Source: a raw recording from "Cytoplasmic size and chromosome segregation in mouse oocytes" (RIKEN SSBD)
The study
Chromosome segregation in oocytes is error prone, and oocytes are unusually large cells. The authors artificially halve or double the cytoplasm of mouse oocytes, film controls alongside, and test whether cytoplasmic size affects the spindle, which has no centrosomes, and the chromosomes in meiosis I.

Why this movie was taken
It is one of many recordings made to compare oocytes of different cytoplasmic size. Whether this oocyte is halved, doubled or control was not recorded. Left: confocal fluorescence, maximum projection of 11 planes 4 µm apart; green (EGFP) is probably spindle microtubules and magenta (mCherry) probably chromosomes, both inferred because the archive names no markers. Right: transmitted light, middle plane only. 162 frames about 5.17 min apart, 0 to 831.9 min; 0.119 µm per pixel, field 53 µm. The stage at the first frame is not recorded. Whole-field jumps are probably microscope re-centring. 34 frames are missing and black. Images are smoothed, gamma 0.8, with fixed contrast per channel and no bleaching correction; weak signal may be mostly background, and depth is lost in the projection. It may be uneventful.

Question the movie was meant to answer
How do the green and magenta signals change in shape, arrangement and position over time in this oocyte, and does the cell divide during the recording?

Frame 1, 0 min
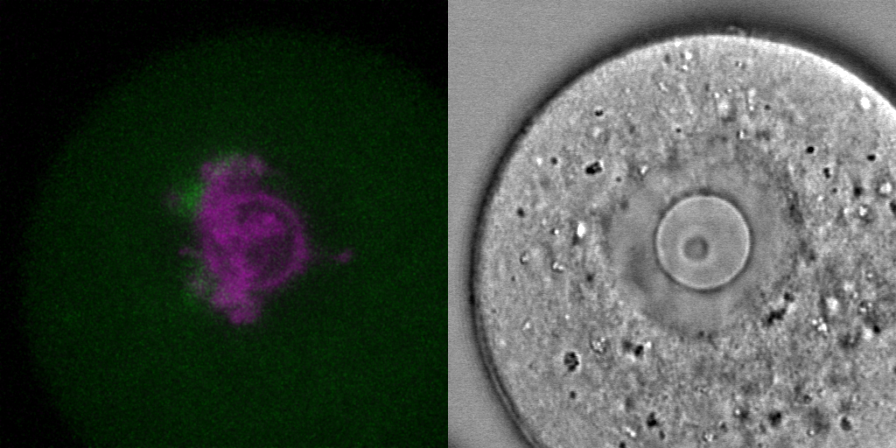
This is a mouse oocyte, which waits in prophase I with a large nucleus, the germinal vesicle. On resuming meiosis, it breaks down the nuclear envelope, condenses its paired chromosomes, builds a spindle without centrosomes from scattered microtubule-organizing centres, and normally moves that spindle to the cortex to expel a small polar body. The experiment asks whether cytoplasmic volume alters this spindle and how reliably it aligns and segregates chromosomes.

The oocyte is at, or just before, germinal vesicle breakdown. In transmitted light, its nucleolus is still a smooth sphere about 11 µm wide with a small internal cavity, sitting in an organelle-poor nuclear zone about 22 µm across. That zone lacks a crisp rim, so the envelope may already be opening. Chromatin, the presumed mCherry signal, encircles the nucleolus and extends from it in irregular clumps, so separate bivalents cannot be resolved. The presumed microtubule reporter is mostly diffuse in the cytoplasm, with a faint patch beside the chromatin that is probably an early organizing centre; no spindle exists yet. The cell's curvature suggests a diameter near 60 µm, below the usual 75–80 µm and compatible with halving, though part of the cell lies out of view.

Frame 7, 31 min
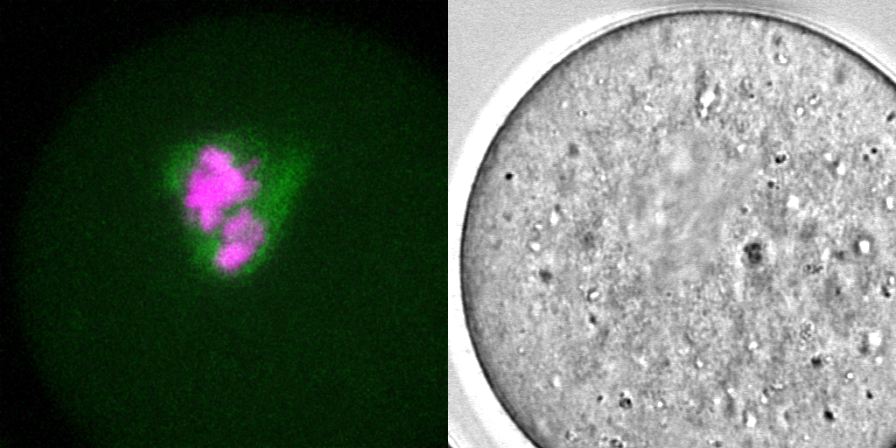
The oocyte has completed germinal vesicle breakdown and begun assembling microtubules around its chromosomes. At 5 min the nucleolus was still about 11 µm wide with chromatin around it. By 16 min it was gone, leaving a small chromatin ring, so the loss took about 10 minutes or less. Cyclin B–CDK1 probably drives this, dismantling the lamina and nucleolus while condensin compacts chromatin. The chromatin becomes denser and much brighter, shrinking from about 20 to 15 µm along its length. It now forms two main clumps, but single bivalents remain unresolved.

The presumed microtubule signal first strengthens as a patch on one side by 21 min, probably a growing organizing centre, then surrounds the chromatin by 31 min with a broad flare on the opposite side. In other mouse oocytes, Ran-GTP around chromosomes promotes such growth. No two poles are evident. At 5 min the organelle-poor nuclear zone still had a recognizable edge, and by 16 min that edge had gone with the nucleolus. The envelope therefore probably opened in the same short window, and its indistinct rim at the start may only have been focus.

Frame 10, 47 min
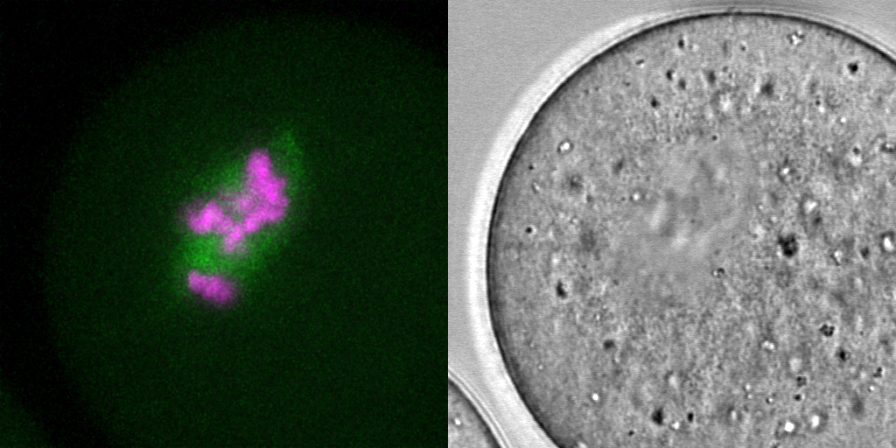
The oocyte's chromosomes are spreading apart as microtubules gather among them, the start of prometaphase. The compact mass has opened by 41 min into a lobed, partly ring-like group with a dimmer centre, and a smaller cluster now lies about 3 µm beyond it. That cluster probably came from the smaller clump seen earlier, but a missing frame hides the separation. Chromatin now spans about 20 µm, up from 15 µm, and its lobes become more distinct by 47 min, although single bivalents remain unresolved.

The presumed microtubule signal has lost its one-sided flare and is now strongest between the main group and the outlying cluster. In other mouse oocytes, a growing microtubule ball pushes bivalents outward, helped by chromokinesins, before they form a belt around the spindle. The same process probably acts here, though early kinetochore attachments or organizing-centre movement could also separate the cluster. The microtubule mass is elongated, but its ends are not clear poles, and the chromosomes are not aligned.

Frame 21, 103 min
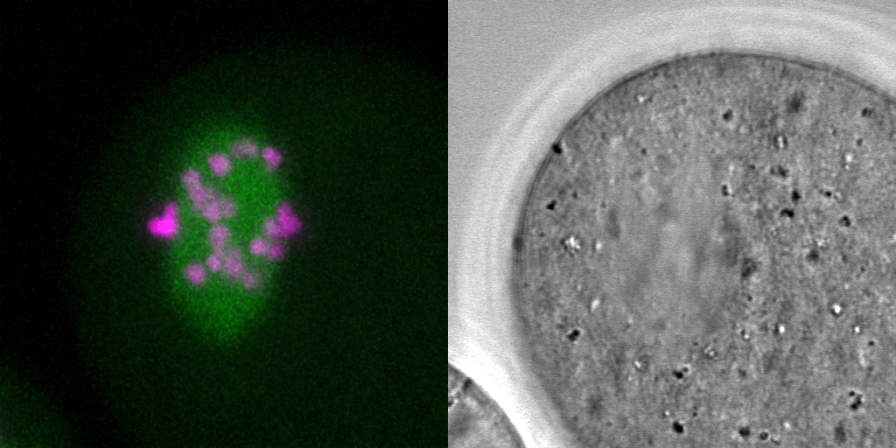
The oocyte's microtubule ball expands and then begins to elongate into a spindle, separating the chromosomes as it grows. The outlying cluster breaks up by 57 min. By 72–83 min chromosome bodies, many probably single bivalents, lie around and over a rounded microtubule mass, supporting the earlier idea that the growing ball pushes them outward.

Between 83 and 103 min the mass lengthens from about 19 to 26–27 µm while widening little. At 83 min chromosomes still capped both ends; now microtubules extend about 7 µm past them at one end and 3 µm at the other. The chromosomes have probably moved toward the middle, though spindle lengthening past them would also contribute. In other mouse oocytes, kinesin-5 sliding elongates the spherical spindle into a bipolar one [PMC12457643]; this probably happens here, but the ends remain broad. Chromosomes still span about 16 µm along the axis, with bright clusters on both flanks, so alignment is incomplete.

The growing spindle also sits closer to one side of the oocyte: its chromosomes move from about 20 to 16 µm from the nearest visible cortex, mostly by 83 min. A slight change in the oocyte's outline explains part of this, and drift or rolling could contribute.

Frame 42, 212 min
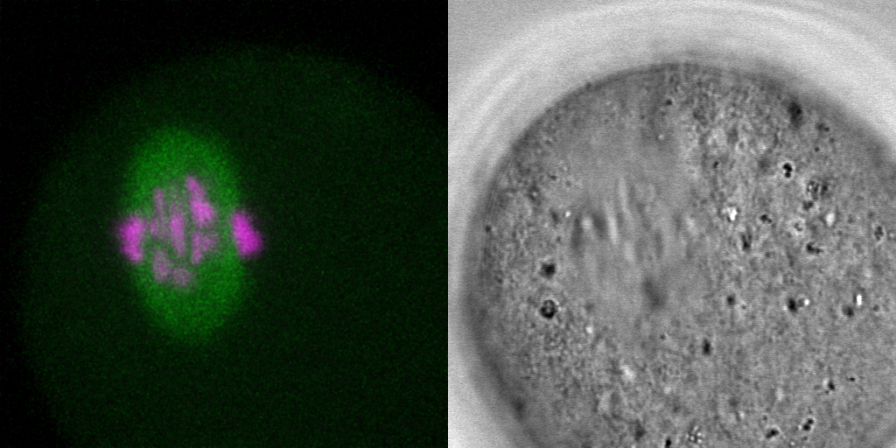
The oocyte draws its chromosomes toward the spindle's middle, and their stretched shape suggests that paired homologues are coming under tension from opposite poles. This congression is not steady. The chromosomes' span along the axis drops to about 14 µm at 119–129 min, widens to about 18 µm at 134 min with single bodies near both ends, then falls to about 11–12 µm by 176 min, with little lasting tightening afterwards. The spindle remains roughly 24–27 µm long throughout, so the swings reflect chromosome movement more than spindle length. Early kinetochore attachments are probably being made and lost, letting some bivalents slip poleward before kinesins and two-sided attachments gather them again.

Many round chromosome bodies become rods parallel to the axis by 155–212 min, matched by parallel streaks in transmitted light. This fits bivalents pulled both ways while cohesin holds homologues together, although reorientation would also lengthen their profiles. Bright clusters still flank the microtubules, consistent with a peripheral chromosome belt. Alignment is therefore incomplete. The spindle is now a smooth barrel with broad ends, typical without centrosomes. Its chromosomes stay about 16–17 µm from the nearest visible cortex, and neither homologue separation nor division is visible.

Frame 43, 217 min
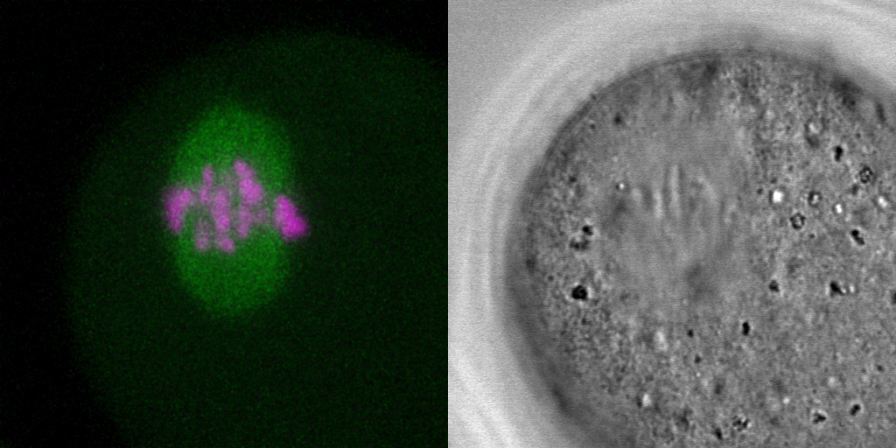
The oocyte remains in late prometaphase, holding its bivalents near the spindle middle without completing alignment or starting segregation. The spindle, organelles and cell edge all shift together by about 5–6 µm, so this is almost certainly re-centring rather than spindle migration; relative to its surroundings, the spindle has not moved detectably.

The microtubule barrel is still about 26 µm long with broad ends. The chromosomes span roughly 11–12 µm along its axis, perhaps slightly less than at 212 min, but one interval cannot separate further congression from small oscillations or tilt. Rod-like bodies still lie along the axis, and transmitted light shows the same parallel streaks, so bivalents are probably still stretched between opposite poles. Clusters persist on both flanks, as expected for a peripheral belt seen from the side. In other mouse oocytes, kinetochore attachments are corrected over hours before anaphase, so this slow phase is not evidence of failure.

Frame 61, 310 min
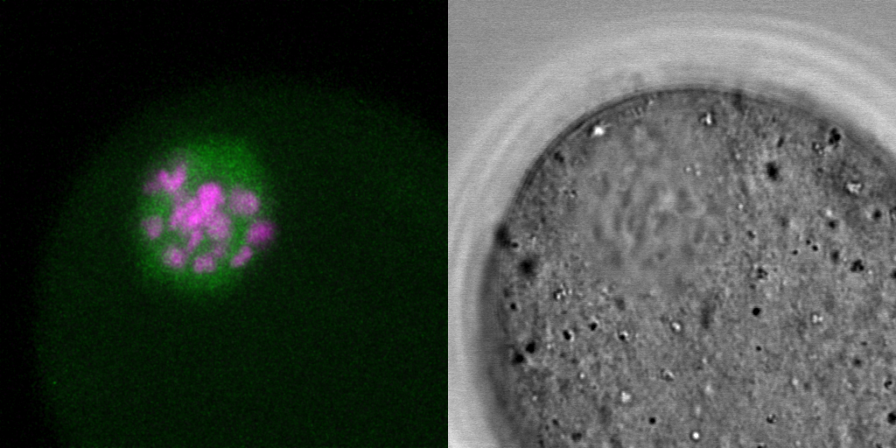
The oocyte gathers its bivalents into a compact plate, one of them strays toward a pole, and then the spindle tips so that we look partly down its axis. From 217 min the chromosomes' span along the axis varies between about 8 and 11 µm, and at 264 min all lie in one plate about 8 µm deep and 15 µm wide. The spindle's projected length shortens only modestly, to about 22–23 µm, so this is mostly real congression toward metaphase.

One interval later, at 269 min, a single body lies about 8 µm from the plate's midline and only 3 µm inside one spindle end, and it is still there at 274 min. It is probably a bivalent that lost its attachment to one pole or attached to only one, so alignment is still being corrected. Its return cannot be followed, because frames are missing and the view changes.

By 289–310 min the spindle outline is nearly round, about 19 by 16 µm. Mostly rounded chromosome bodies fill a disc about as wide as the earlier plate, and the streaks in transmitted light have become a mottled patch. This fits a tilted plate better than scattered chromosomes. The chromosomes also lie closer to the nearest visible cortex, about 14 instead of 17 µm; spindle migration and rolling of the oocyte could both contribute to this and to the tilt. Segregation is not evident.

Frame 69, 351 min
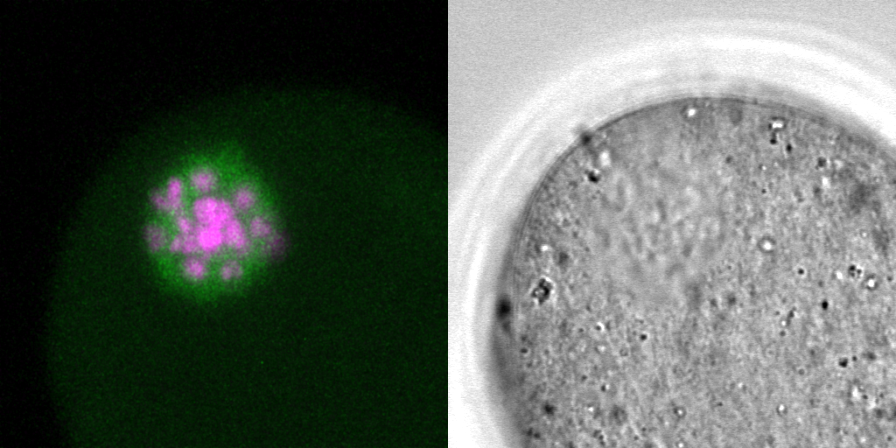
The oocyte holds its bivalents in a plate while the spindle's tilt toward us varies, so it is probably at or near metaphase and has not begun segregation. The chromosomes' span along the visible axis narrows to about 10–11 µm at 331 min as the spindle outline lengthens to about 20 µm and axial streaks return in transmitted light. By 351 min the spindle is nearly round again, about 16–18 µm across, and the chromosomes fill a disc. Lengthening as the plate narrows supports the earlier tilt reading; scattering alone would not explain it. Spindle rocking and oocyte rolling both remain possible.

Seen partly down the axis, an outer ring of bivalents surrounds a bright central cluster. In other mouse oocytes, bivalents move from the early belt into the spindle interior, which this arrangement fits, though projection could superimpose chromosomes at different depths. The spindle shows no clear approach to the visible cortex.

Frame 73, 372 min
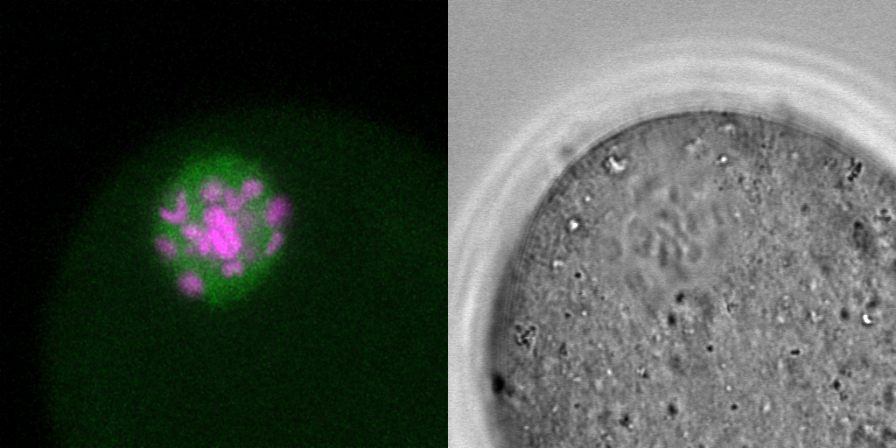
The oocyte still holds its bivalents near metaphase, seen largely down the spindle axis, without visible homologue separation or division. The spindle stays about 16 by 18 µm in outline and the chromosomes still form a central cluster with outlying bodies. Parallel streaks appear in transmitted light at 367 min and become a mottled patch by 372 min, so the tilt is probably still varying. A mark at the cell margin and a nearby granule shift several micrometres the same way along the edge, suggesting that oocyte rolling contributes, though other landmarks move less.

Individual chromosomes are still adjusting within this arrangement. One outer body shifts roughly 1–2 µm relative to its neighbour and ends at the spindle margin; small kinetochore-driven movement or tilt could explain this. Another, at the rim, already looked V-shaped at 320 min and is a clear V at 367–372 min. It is probably a bivalent whose homologues remain joined by a chiasma, although two overlapping bivalents could look similar. The chromosomes now lie about 12–13 µm from the nearest visible cortex, about 1 µm nearer than at 351 min, which rolling alone could produce.

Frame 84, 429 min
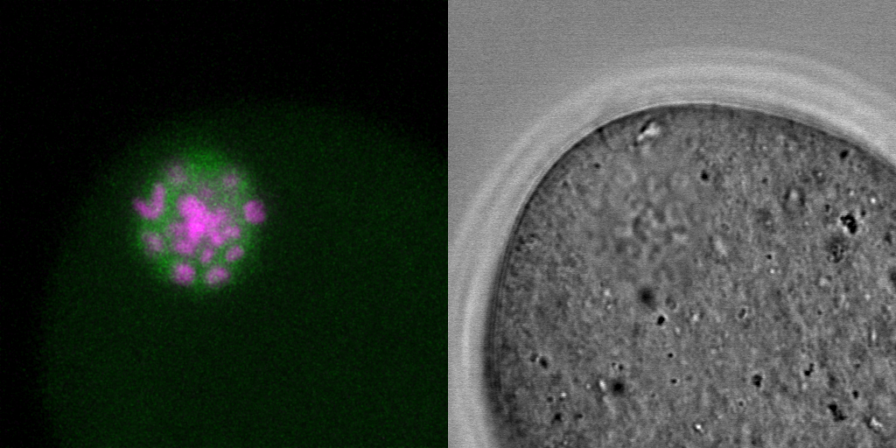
The oocyte holds its bivalents in a nearly unchanged metaphase-like arrangement, with no sign of homologue separation. The V-shaped body keeps its form and its place at the plate's rim in most frames, and a two-lobed neighbour along the rim is repeatedly recognizable. Such persistence makes a single bivalent held by a chiasma more likely than chance overlap, and suggests that kinetochore attachments now restrain most chromosomes to small movements. The outer ring and central cluster remain, still about 16 µm across, so the axis is probably still pointing largely toward us. Axial streaks return around 408 min and become mottled again, consistent with continued mild rocking.

The spindle continues a slow approach to the nearest visible cortex. Its chromosomes lie about 12 µm away now, against 14 µm at 310–351 min and 17 µm before 274 min, a drift of about 2 µm per hour overall. In other mouse oocytes, actin drives the spindle from the centre to the cortex during meiosis I [PMC6959240], and this drift probably includes such migration. Rolling that brings the spindle toward the cell's visible rim or away from it would also change this distance.

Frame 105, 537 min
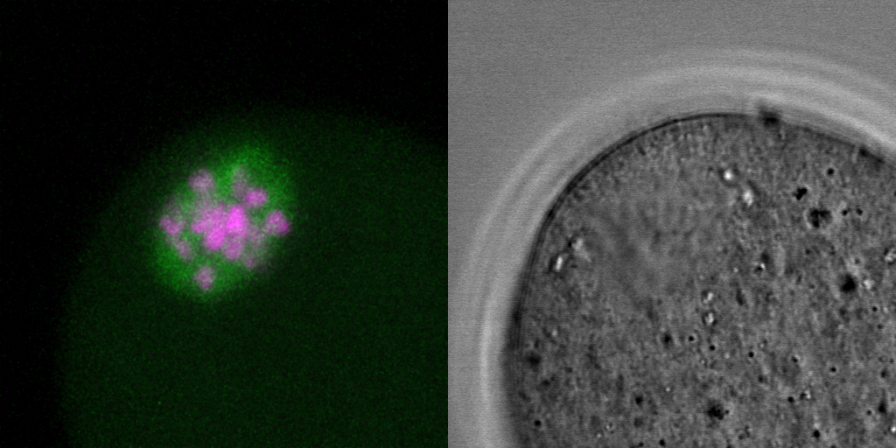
The oocyte remains near metaphase, about 8.5–9 hours after germinal vesicle breakdown, with its bivalents in one group and no homologue separation or division. In one study of mouse oocytes, anaphase and polar body extrusion came 7–9 hours after breakdown [PMC6168559]. This oocyte is therefore at the late end of that range, though timing varies and this is not clear evidence of arrest. Anaphase awaits the moment the spindle checkpoint lets the APC/C destroy cyclin B and securin.

The spindle keeps changing its orientation. Its longer projected direction swings between frames, and by 517–537 min its outline has lengthened from about 17 to 20–21 µm, with microtubules visible beyond the chromosomes at both ends. We are therefore probably seeing it more from the side, although slight elongation is possible. The V-shaped body is lost at 444–465 min and returns at the same rim position by 475–486 min, so tilt, rather than chromosome rearrangement, explains much of the changing pattern. Granules also change extensively, which supports oocyte rolling. The earlier approach to the cortex levels off: the spindle centre stays about 11–12 µm from it, so with a half-width near 7–8 µm the spindle's flank lies only about 4 µm beneath the surface.

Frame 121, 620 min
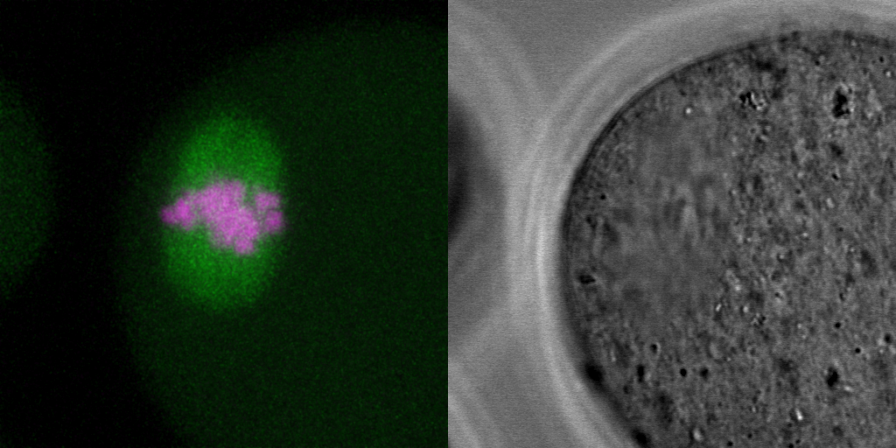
The oocyte remains in metaphase I, about 10 hours after germinal vesicle breakdown, with its bivalents in a plate and neither homologue separation nor division. Its spindle turns side-on between 537 and 579 min. The outline lengthens from about 20 to 24–25 µm as the disc of chromosomes narrows into a bar about 8 µm thick, with microtubule-filled halves on both sides. This supports the earlier tilt reading and makes lasting chromosome scattering unlikely. No body now lies near either pole, so the bivalent that strayed there at 269–274 min has rejoined the plate.

By 605–620 min the plate still spans about 8–9 µm along the axis, with irregular edges and a body at its cortex-side margin. Slight tilt or imperfect alignment could explain this; two separating groups are absent.

The spindle lies roughly parallel to the nearest cortex, its axis about 75–85° from the direction toward it, and its centre stays about 11–12 µm away, so it is off-centre but no longer approaching. Surface landmarks move in different directions along the edge, which in-plane rotation alone cannot explain; out-of-plane rolling or cortical flow probably contributes.

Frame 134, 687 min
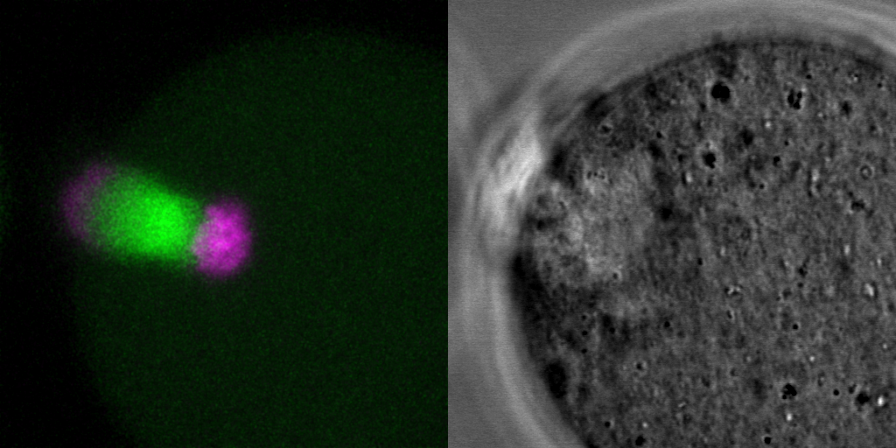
The oocyte turns its spindle toward the cortex and enters anaphase I, separating its homologues and starting to push one set outward into a polar body. From 620 to 661 min the spindle rotates from nearly parallel to the nearest cortex (about 75° from the direction toward it) to about 35°, with the chromosomes still one group. By 667 min two groups lie about 10 µm apart and the angle is near 20°, so visible separation began within about 5 minutes, 10.8–11 hours after germinal vesicle breakdown. Much of the turn therefore precedes visible anaphase. Oocyte rolling alone should not change the spindle's angle to its own cortex, so the spindle probably rotated, although tilt affects the projected value. Separase probably cut arm cohesin once the APC/C destroyed securin and cyclin B.

The cortex bulges by 672 min, within about 10 minutes of separation, and tilt makes the groups overlap at 677 min. By 687 min they are about 16 µm apart along an axis pointing straight at the cortex, the outer one in the protrusion and probably dimmed by depth. The microtubule array's centre moves from about 14 to 8 µm from the cell outline. In other mouse oocytes, falling CDK1 activity triggers actin that drives the spindle into the cortex after anaphase onset and makes it protrude [PMC6168559]; the same process probably acts here. The spindle narrows to about 10 µm and its microtubule signal brightens between the groups, consistent with a bundled central spindle. No lagging chromosome is evident, though overlap could hide one, and cytokinesis is not visibly complete.

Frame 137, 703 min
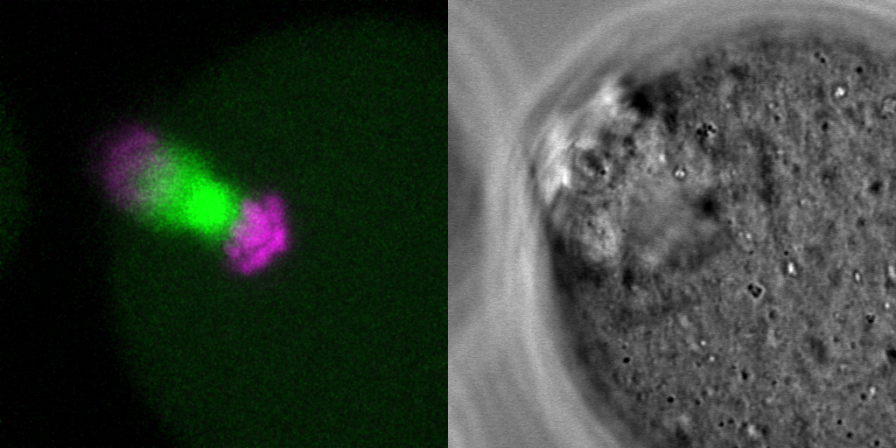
The oocyte has moved from rapid homologue separation into late anaphase or early telophase, when it reorganizes the microtubules between the two sets. The sets went from 10 to 16 µm apart between 667 and 687 min but are only about 17 µm apart now, so projected separation has slowed sharply, although tilt could hide some lengthening.

The microtubule array narrows to roughly 6–7 µm near the inner set, and its signal concentrates into a bright focus there. This probably reflects antiparallel microtubules bundling, through PRC1 and kinesins, into a central spindle, perhaps squeezed by the actomyosin ring. The focus lies nearer the inner set, but depth probably dims the outer half. A complete cleavage furrow is not visible, so division is unconfirmed.

The inner set flattens into a plate by 692 min, then shows a lobed, partly ring-like outline; tilt could contribute. No lagging chromosome is evident. The spindle axis turns about 15° as landmarks shift, consistent with continued rolling.

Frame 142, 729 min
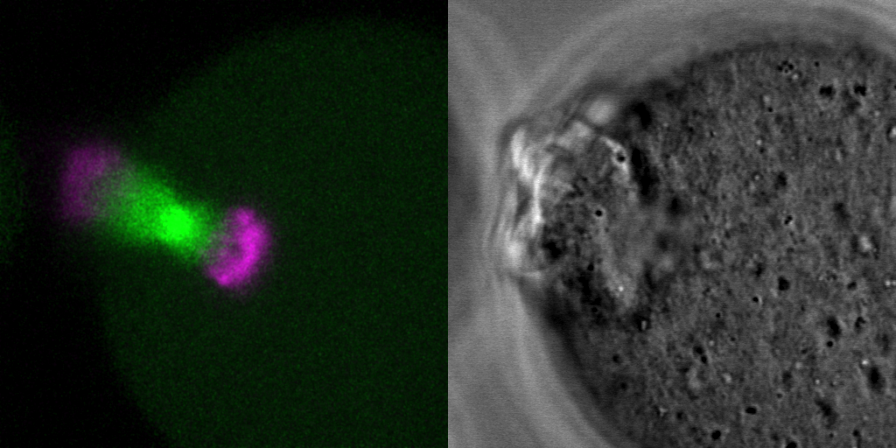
The oocyte is progressing through late anaphase or early telophase, condensing its central spindle while the outer homologue set settles into a growing polar body protrusion. The sets move from about 17 to 19 µm apart, mostly between 708 and 713 min, then hold steady, so spindle elongation is probably nearly finished; a small tilt could produce the same step.

The microtubule focus narrows from about 6 to 4 µm and the remaining array dims. A weaker zone opens between the focus and the inner set, whose distance grows by roughly 1.5 µm. This fits microtubules disassembling near chromosomes while antiparallel bundles persist, probably as a midbody precursor compressed by the actomyosin ring. The focus lies near the protrusion's base, where a furrow would be expected.

The protruding cortex becomes lobed and ruffled, probably through actomyosin contraction, but no complete furrow is visible. The inner set curves into a crescent opening toward the spindle, suggesting chromosome arms trailing behind poleward-moving kinetochores. No lagging chromosome is evident.

